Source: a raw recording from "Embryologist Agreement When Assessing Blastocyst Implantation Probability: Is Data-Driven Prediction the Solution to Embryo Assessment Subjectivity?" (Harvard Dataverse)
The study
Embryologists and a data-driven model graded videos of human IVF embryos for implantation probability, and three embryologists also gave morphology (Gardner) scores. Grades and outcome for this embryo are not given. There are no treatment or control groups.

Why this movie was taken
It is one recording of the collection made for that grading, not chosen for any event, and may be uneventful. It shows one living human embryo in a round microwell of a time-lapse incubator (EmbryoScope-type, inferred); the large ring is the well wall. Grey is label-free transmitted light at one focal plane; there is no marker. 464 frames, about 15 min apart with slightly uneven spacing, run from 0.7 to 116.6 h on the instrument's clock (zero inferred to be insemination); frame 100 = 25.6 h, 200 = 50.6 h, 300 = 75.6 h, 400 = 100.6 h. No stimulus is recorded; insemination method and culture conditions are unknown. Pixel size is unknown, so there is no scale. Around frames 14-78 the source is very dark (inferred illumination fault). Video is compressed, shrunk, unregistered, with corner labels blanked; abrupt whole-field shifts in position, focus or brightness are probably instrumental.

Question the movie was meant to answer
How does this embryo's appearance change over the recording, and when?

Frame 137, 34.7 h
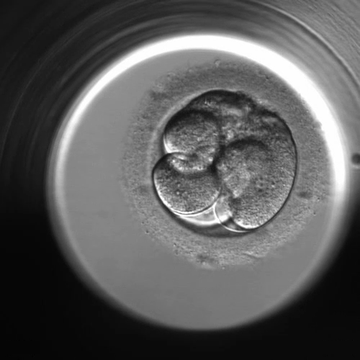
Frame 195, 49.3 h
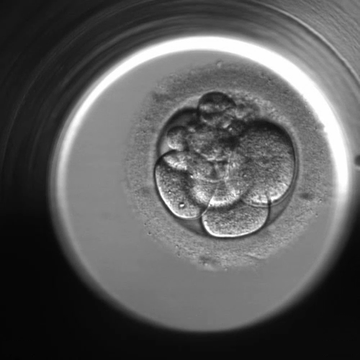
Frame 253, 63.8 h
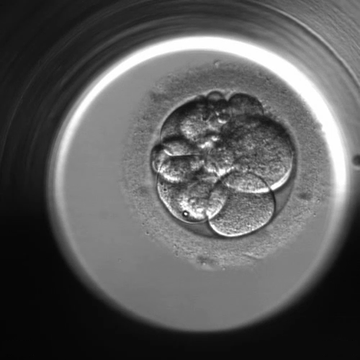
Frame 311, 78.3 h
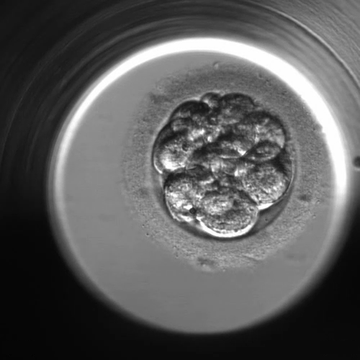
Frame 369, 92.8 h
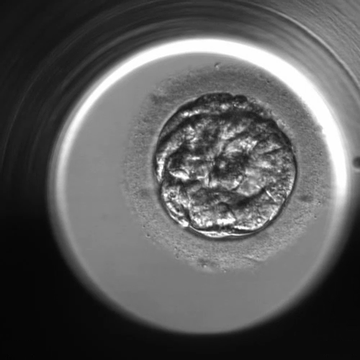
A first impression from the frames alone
A zygote that reaches three bodies within about two hours of first cleavage still makes a blastocyst. Seen: two pronuclei at 20.2-20.5 h, gone by 20.7 h. Cleavage shows at 23.0 h, with surface ruffling at 23.7 h and three large bodies by 25.0 h. One body (27.0 h) is granular, vesicular and lobed, while the others are smooth. A cavity is present by 103.3 h. Known: direct one-to-three cleavage usually carries chromosome missegregation and poor blastocyst formation. Inference: the third body may be not a true daughter but a large anucleate piece of cytoplasm shed during a violent cytokinesis. The apparent direct cleavage would then be a two-cell division plus a cytoplast, which would explain the good later progress.

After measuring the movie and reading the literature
Three-part first cleavage, yet a blastocyst forms
One human embryo split into two cells and within two hours gained a third, smaller body from its ruffling edge, yet still formed an expanded blastocyst; whether the third body was a true cell or shed cytoplasm cannot be settled from this film.

The deciding test, whether the third body contained DNA, cannot be run on this label-free, single-plane film. What follows is one embryo (1 of 1), with no clear repeat in 3 other movies.

The observation holds. Two pronuclei are visible until 20.5 h and gone at 20.7 h. The zygote is a single sphere until frame 89, and at frame 90 (23.0 h) there are two bodies. Their upper edge ruffles and blebs, and between frames 95 and 97 a third body swells from that sector. Three closed outlines persist for hours, so projection alone did not make it. The order is two, then three about 1.75 h later, not an instant three-way split. The lobed body at 96-99 is the middle smooth cell, not the third, contrary to the first report.

The third body is the smallest, roughly 6-10% of zygote volume if spherical. At frame 98 it has a clear rim (SD 6.3 against 11.8 in the lower cell), but by frame 108 that is gone (10.3 against 9.6), which weakens the idea of lasting organelle-poor cytoplasm. The lower cell divides at 33.2 h. The middle cell, a round outline of about 42 px radius at frames 134-135, is replaced by frame 138 by two bodies of 28.5 and 30 px, leaving four smooth cells and a granular heap. The simplest bookkeeping is two dividing cells plus a piece that did not clearly divide. Against it, the two presumed daughters are 32% short in volume, and the upper-left one is as large as the third body, so identities could be swapped across 15-min gaps. A small ring over the third body at 131-134 might be a nucleus, and only the lower cell gave a usable nuclear signal.

Debris and small bodies lie outside the compacting mass at 86-95 h; I could not trace the third body into them. A definite cavity is present by 103 h.

The other movies show small fragments with two cells, brief ruffling with two cells, and debris with an unclear count.

The record is silent on cleavage and the paper was not accessible. The nearest paper opened, PMC11180787, reports blastocysts in about 29% of embryos that pass through two cells to three within 5 h, against about 4% after instant three-way cleavage, so the outcome needs no special explanation. Cells lacking a nucleus are also described. What is seen is ordinary in kind; the shed-cytoplasm cause remains plausible but untested.

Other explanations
(1) Chromatin-containing third blastomere (abnormal or tripolar mitosis with late separation) that stalls, fragments or persists: for, common known cause, possible ring at 131-134, size match to the upper-left cell, granularity normal by 108; against, two bodies first, bleb-like origin, no clear division. 0.38. (2) True rapid second division of one daughter: for, fits the clinical fast-cleavage timing; against, 1.75 h is too short for a normal cycle (established knowledge) and the third body is small. 0.08. (3) Third body simply becomes the upper-left cell at 137, middle undivided: for, same place and size; against, the middle circle (0.23-0.24 volume) would have to shrink to 0.084-0.092. This is a tracking alternative folded into rival 1. (4) Projection artefact with only two bodies: against, three distinct closed outlines over frames 97-130. 0.03. (5) Mixed or other, 0.06.

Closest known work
Nearest, PMC11180787 (opened): zygote to three cells, instant (41/922 formed blastocysts, 4 usable) versus fast within 5 h via two cells (467/1,587 formed blastocysts, 108 usable). Same: two-then-three timing with a blastocyst, so the outcome here is not exceptional. Differs: it treats the third body as a cell. PMC10875028 (opened at passages): multipolar divisions can leave one or more cells lacking a nucleus; the empty-cell idea is in print, though attributed to multipolar division. PMC5982554 (opened at passages): blastomeres with no apparent nucleus on day 2 lower blastocyst odds (OR 0.57). PMC5575028 (opened at passages): 65/89 cells from arrested embryos and 9/11 excluded cells had detectable DNA. PMC8356461, PMC7539487: abstracts only. PMC6396419 could not be opened. Left as new: only a single frame-by-frame example of a large third body emerging from a ruffled sector after a two-cell division.

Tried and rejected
Texture-patch traces for nuclear breakdown: informative only in the lower cell. Frame averaging to find a nucleus in the third body: none clear, but the middle cell's nucleus is poorly seen too, so low power. Persistent clear rim as a mark of shed cytoplasm: real at frame 98, gone by 108, so dropped. Frame-difference trace cannot assign events to a body. Hand outline of the middle cell at 114 is too small because of overlap. Excerpting: all 15-min frames were looked at over 79-104 and 131-142; identities are lost between some frames. Projection could mix bodies at 135-138 and bias volumes; averaging was used only for the nucleus search; neither made the three outlines.

